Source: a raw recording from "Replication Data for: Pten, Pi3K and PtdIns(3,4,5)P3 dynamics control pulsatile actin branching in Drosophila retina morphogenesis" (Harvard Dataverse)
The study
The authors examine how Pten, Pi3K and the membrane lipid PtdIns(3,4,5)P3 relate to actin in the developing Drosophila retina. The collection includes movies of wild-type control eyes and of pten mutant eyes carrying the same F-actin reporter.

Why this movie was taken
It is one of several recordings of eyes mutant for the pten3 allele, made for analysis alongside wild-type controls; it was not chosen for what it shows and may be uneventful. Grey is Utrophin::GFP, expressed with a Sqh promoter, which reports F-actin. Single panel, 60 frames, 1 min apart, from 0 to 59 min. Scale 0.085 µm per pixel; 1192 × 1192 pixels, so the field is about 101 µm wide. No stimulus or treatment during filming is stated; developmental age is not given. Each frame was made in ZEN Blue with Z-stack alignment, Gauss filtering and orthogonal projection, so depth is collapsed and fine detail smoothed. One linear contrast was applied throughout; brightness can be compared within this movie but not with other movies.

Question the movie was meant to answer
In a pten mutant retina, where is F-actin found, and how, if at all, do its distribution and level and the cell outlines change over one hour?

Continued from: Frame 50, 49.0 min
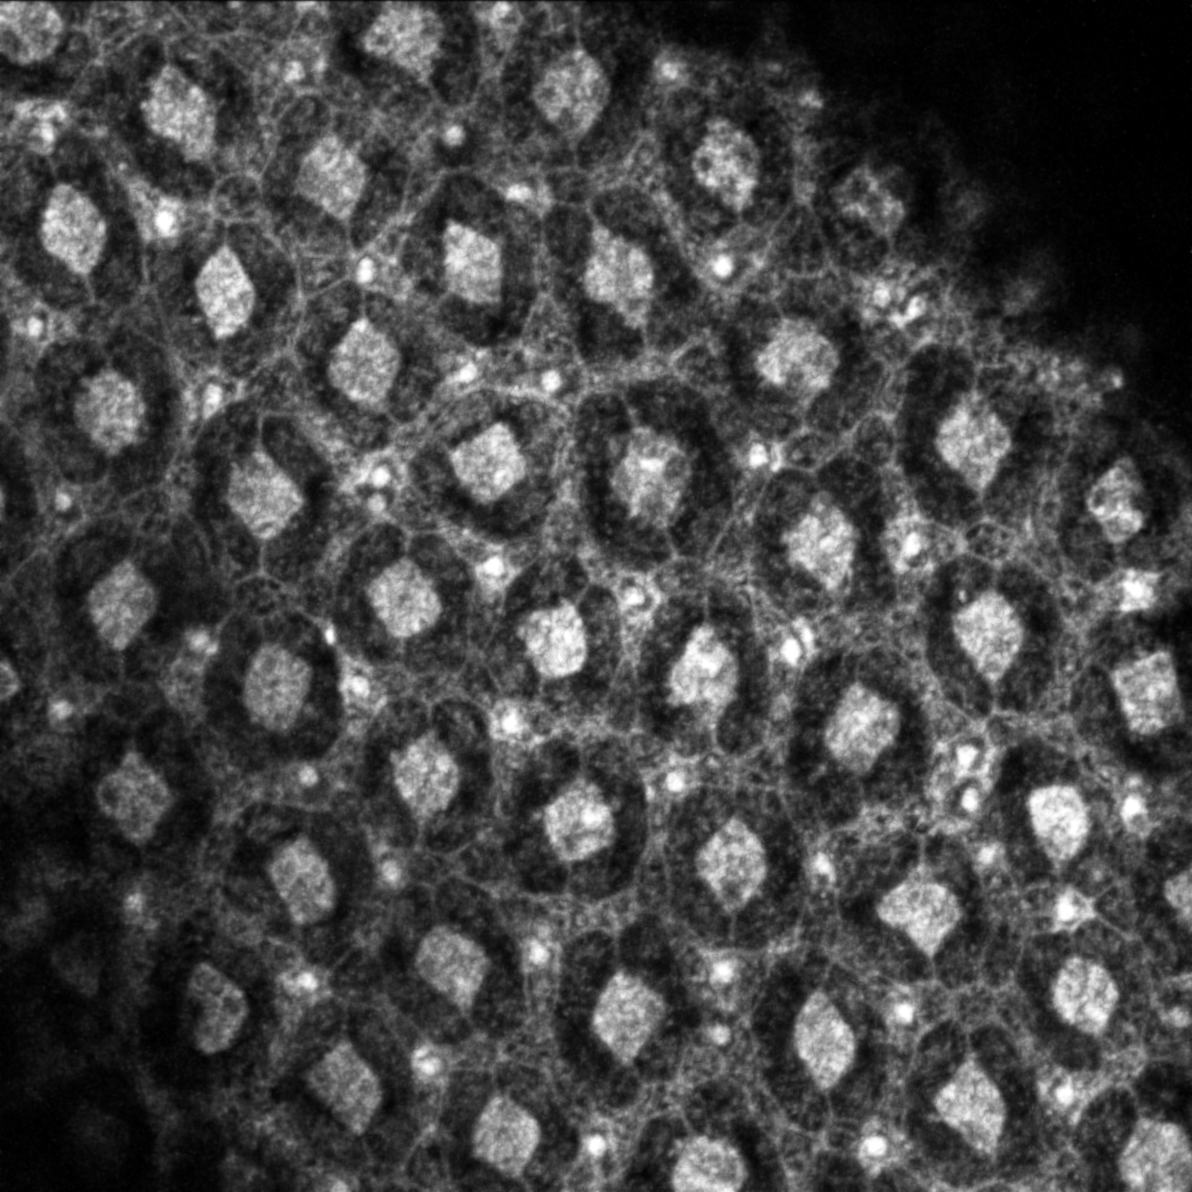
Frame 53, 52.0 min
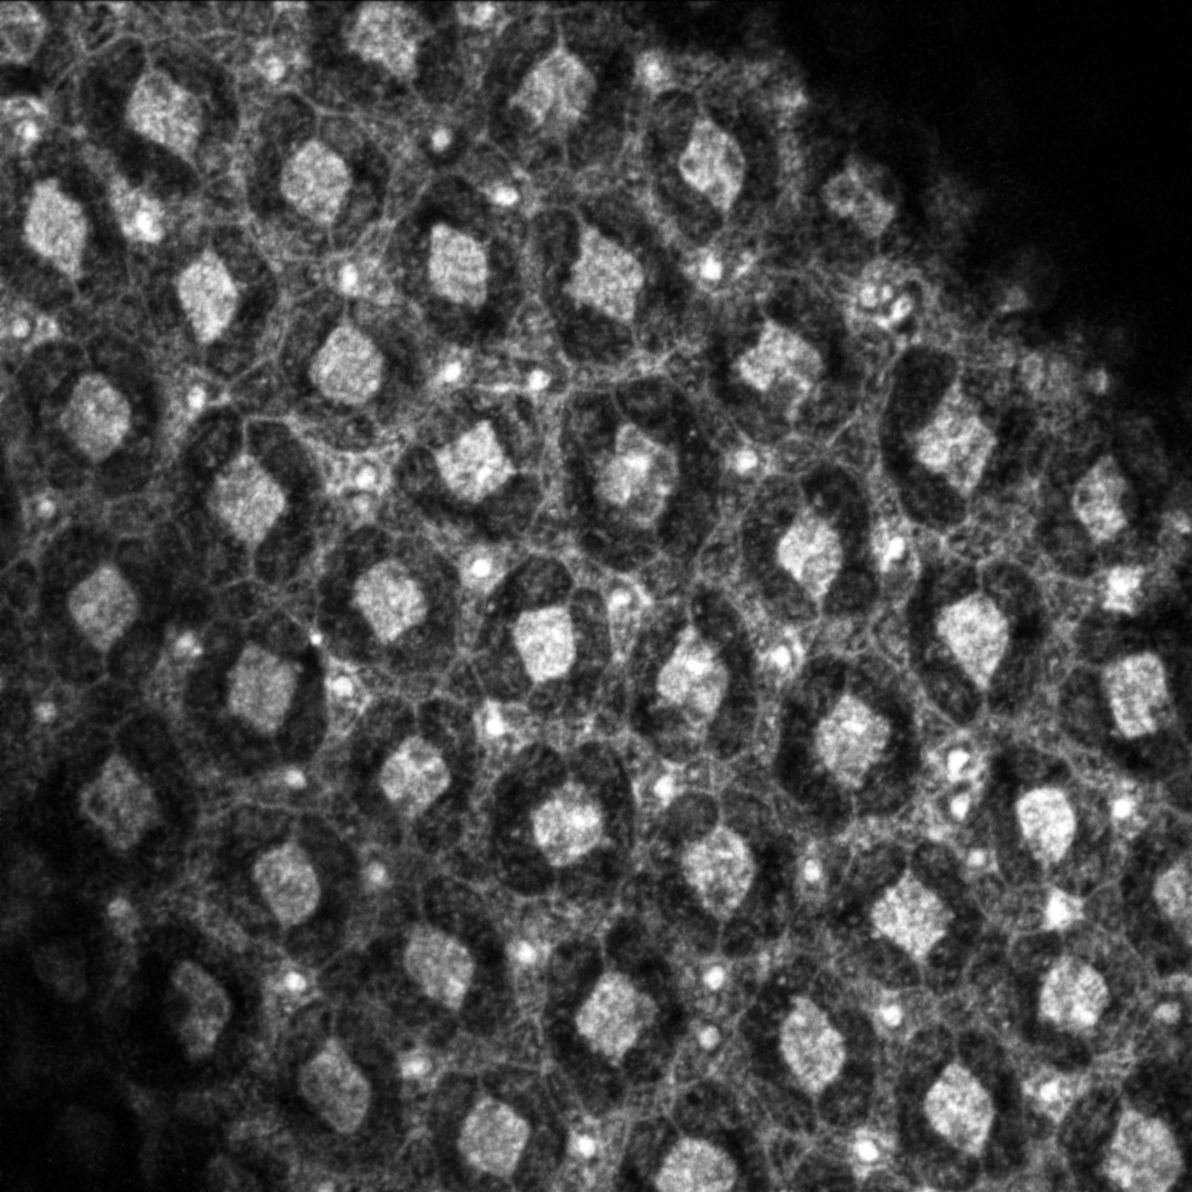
Primary pigment cells change F-actin one at a time. In the unit just left of the large ommatidium, the upper right primary, meshy for the past half hour, now carries somewhat less F-actin than before at 50 to 52 min, while its lower left partner stays poor. Two units left, the upper primaries were already F-actin-poor and stay so, with a few bright specks at 51 to 52 min. The lattice along their upper right border forms dense strands beside a pair of bristle cores, probably local assembly or contraction, with no matching change in the primaries next to it.

Cone-primary corners also reverse. Low in the right half, the lopsided wedge retracts its left corner and becomes a more regular diamond by 51 to 52 min. Above and to the left of the large unit, a pointed cone group blunts at its upper pole, while the group at the large unit's upper right becomes notched. The large unit's cone group keeps its F-actin focus but becomes ragged again. Cell arrangement holds.

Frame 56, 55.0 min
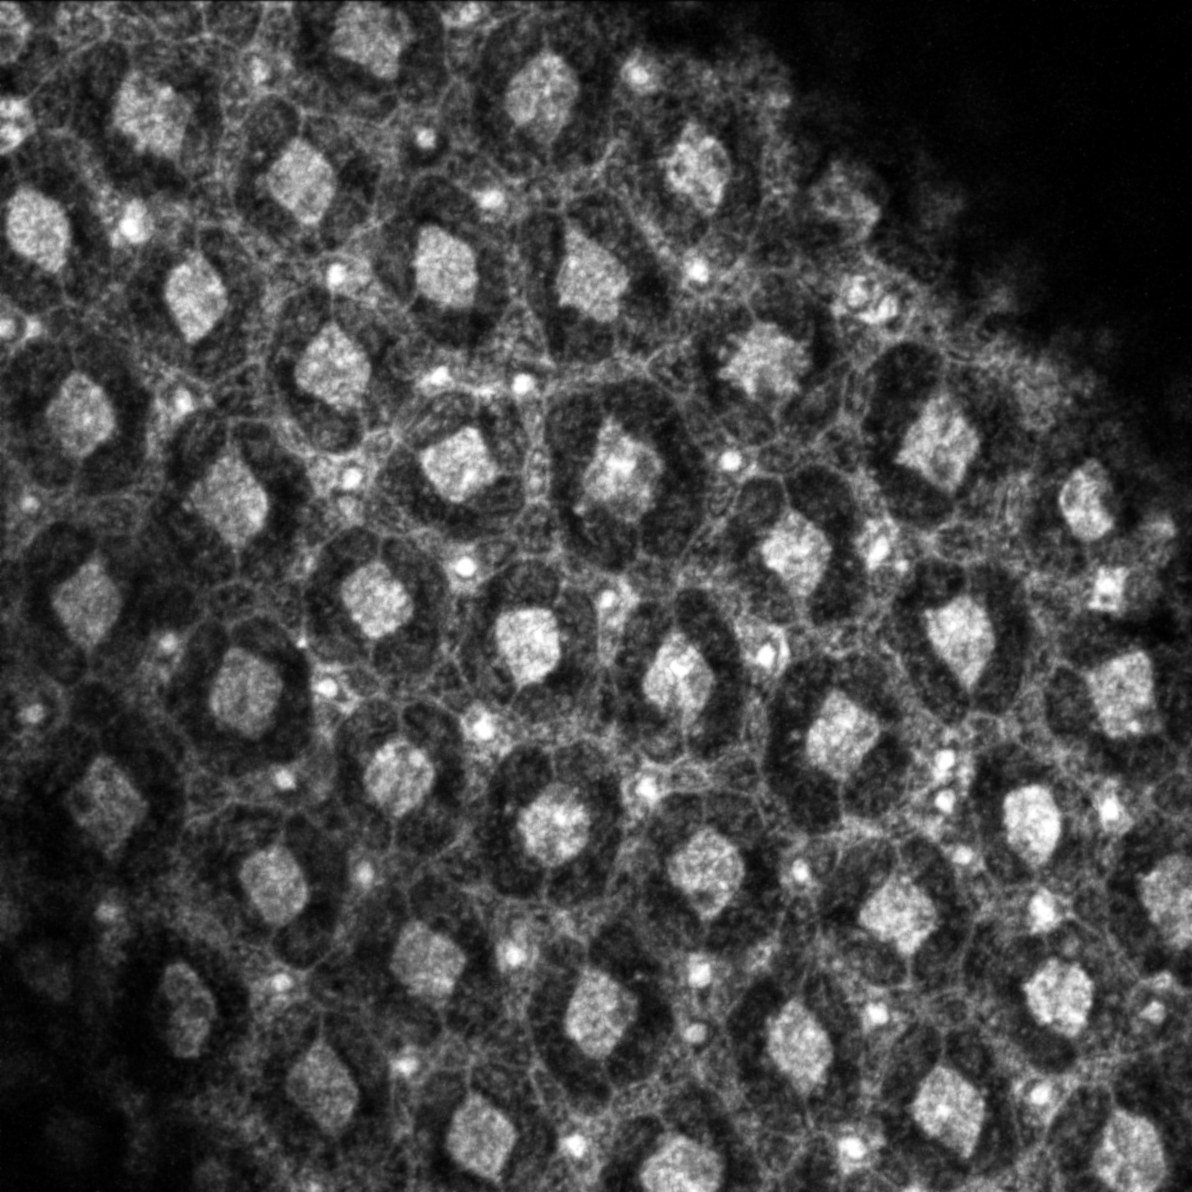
Cone-primary contacts now tighten in several ommatidia while fraying in another, still without a shared rhythm. Two units below the large ommatidium, on its right, a rounded cone group straightens into an angular diamond by 54 min and holds a right-hand corner at 55 min. Its upper left neighbour goes from ragged to a pointed lens. Above that pair, another group loses its lower point and broadens. The notched group at the large unit's upper right fills in but gains short spikes that reach into the primaries, perhaps protrusions or local tugs. The large unit's cone group draws toward its upper left into a wedge again, as it did at 45 min, and keeps its F-actin focus.

Lattice clearing moves as well: F-actin-poor spaces around the paired bristle cores on the right fill in, while a triangular rim separates from a single core between the new diamond and its lens-shaped neighbour. The narrow lattice cell left of the large unit becomes more sharply outlined, probably by actin along its two borders. Cell arrangement holds.

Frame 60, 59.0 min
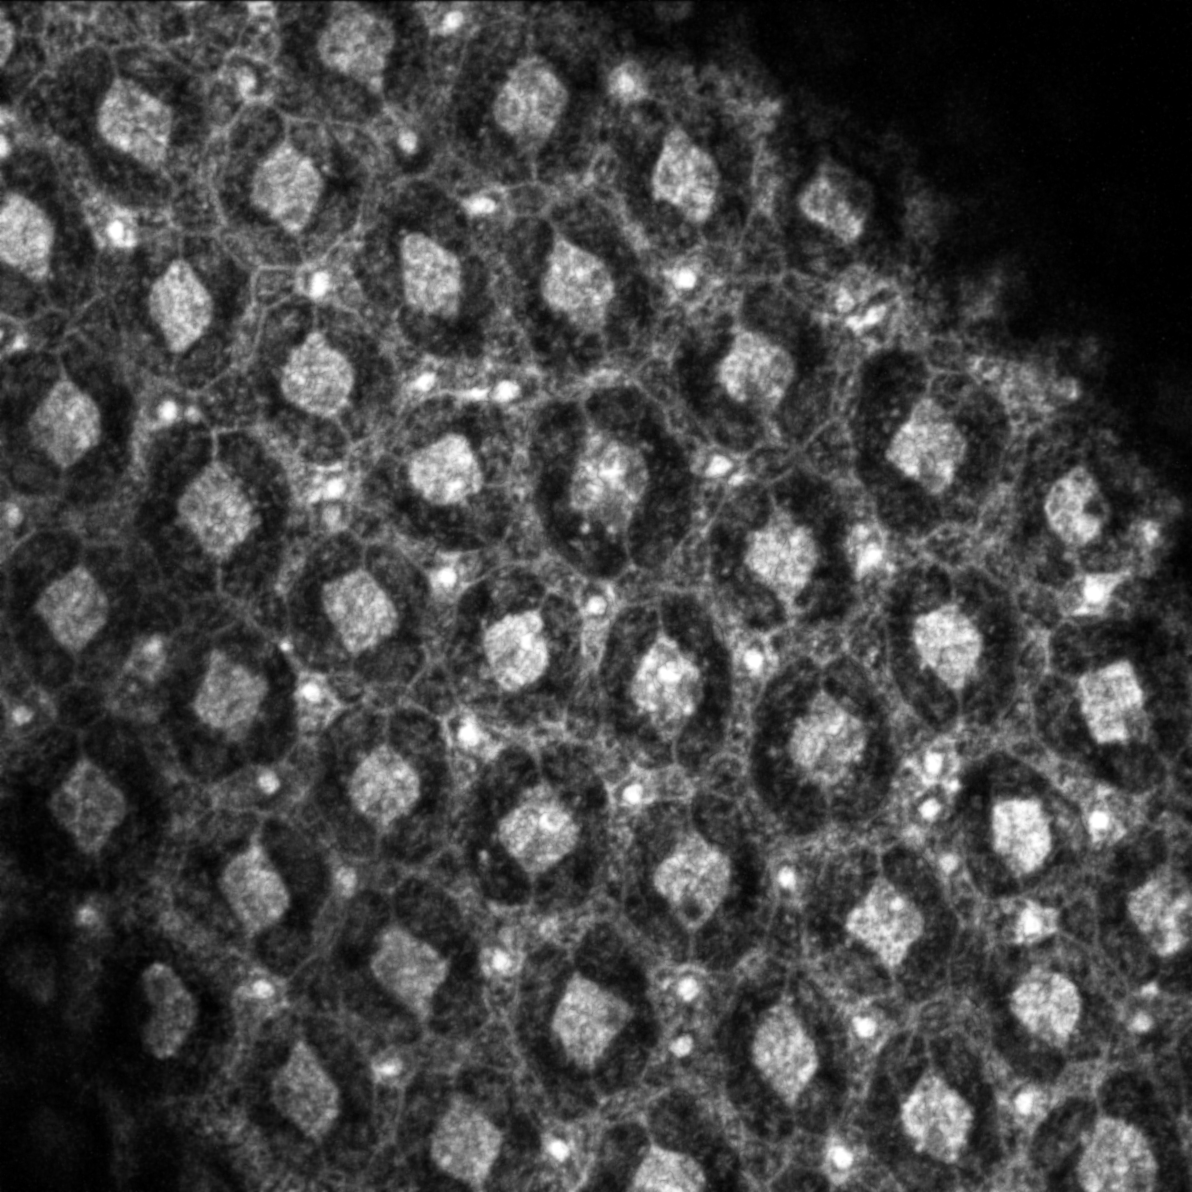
Cone-primary contacts keep reversing to the end of the hour. Two units below the large ommatidium, on its right, the cone group that had sharpened into a diamond becomes ragged by 59 min inside a rounder ring of primaries, whose F-actin stays low without further clearing. The large unit's cone group relaxes from a wedge to an oval but keeps a diffuse central focus. Its spiky upper right neighbour smooths, so those spikes were brief, whether protrusions or tugs. The lattice left of the large unit shows no further narrowing. Above it, an F-actin streak forms between two bristle cores from 57 min, probably new assembly or contraction in the cell between them.

Over the hour, F-actin stays richest in cone groups and bristle cores and no neighbour exchange is evident. Two slow tissue-wide drifts occur: most cone groups dim by about a tenth, the lattice somewhat less, and ommatidial spacing grows by about 3%. Bleaching, focus and flattening could explain both. Corner changes last about two minutes and are uncorrelated between ommatidia, which favours turnover and shifting local tension within a stable arrangement. Whether Pten loss alters their strength or timing requires comparison with wild type.

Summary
In this pten mutant retina, a stable cell arrangement carries a constantly changing apical actin network. Cone-cell groups hold a dense F-actin meshwork and probable bristle cores form bright spots. Primary pigment cells stay F-actin-poor, and lattice cells are intermediate (0 to 59 min). Cone-primary corners sharpen and blunt by about 0.2 to 0.3 µm, lose their memory within about 3 min, and are uncorrelated between ommatidia and nearly so between poles of one group. One bristle-associated patch below the large ommatidium holds steady for about 17 min, shrinks by about 40% at 22 min, regrows by 28 min and ends smaller. Other bristle sites clear into F-actin-poor rings and refill (18 to 49 min). Primaries change singly: left of the large ommatidium, one primary stays meshy while its partner is poor (about 28 to 48 min). Filament turnover and local actomyosin tension probably drive these changes; in other work, pulsing actomyosin in lattice and primary cells shapes this epithelium [PMC12848579]. Myosin and tension were not measured here. Focus steps at 14 and 24 min limit intensity comparisons.

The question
The movie answers this partly. F-actin is richest in cone groups and probable bristle cores, intermediate in the lattice, lowest in primaries, and this order holds throughout. Local change is clear: corners reverse (3 to 9 min), a bristle-site patch shrinks and regrows (19 to 28 min), and primaries gain or lose mesh over ten minutes or more. Tissue-wide, most cone groups dim by about 10%, the lattice by about 6%, and ommatidial spacing grows by about 3%; bleaching, focus or flattening could explain these. No neighbour exchange was evident. In the two wild-type recordings, cone-corner fluctuations are of similar size and duration, so this restlessness is not peculiar to the mutant. Wild-type cone groups look more centre-bright and ragged, and those in both pten eyes more even and sharp-edged. With two eyes per genotype, unknown ages and different contrast, this is only suggestive, and PtdIns(3,4,5)P3 is not visible.

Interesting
1. The large ommatidium is already the largest of those measured at 0 min (about 165 µm² against 104 to 141) and grows about 6%, no more than its neighbours on average. What changes lastingly is its cone group: it becomes ragged and its central F-actin focus stands out more over the hour (peak 1.2 to 1.4 times the group's median). It comes to resemble wild-type cone groups, so maturation or local depth may explain it as well as misregulated actin. I am fairly sure of the trend, unsure of the cause. Longer imaging of staged eyes would test this.

2. The two primaries of one ommatidium can differ in cortical mesh for about 20 min, with the boundary at their junction. Each cell may set its own actin assembly, or the two may lie at different depths. I am fairly sure of the difference. Full Z-stacks with a membrane and a myosin marker would separate these.

3. Some lattice sites hold two bright cores close together, for example on the right at 24 and 59 min. The other pten eye also has such pairs, while the in-focus centres of both wild-type eyes show single cores in a regular array. Duplicated or misplaced bristles are therefore likely, though core identity is inferred. Bristle-lineage markers in mutant and wild-type eyes would resolve it.

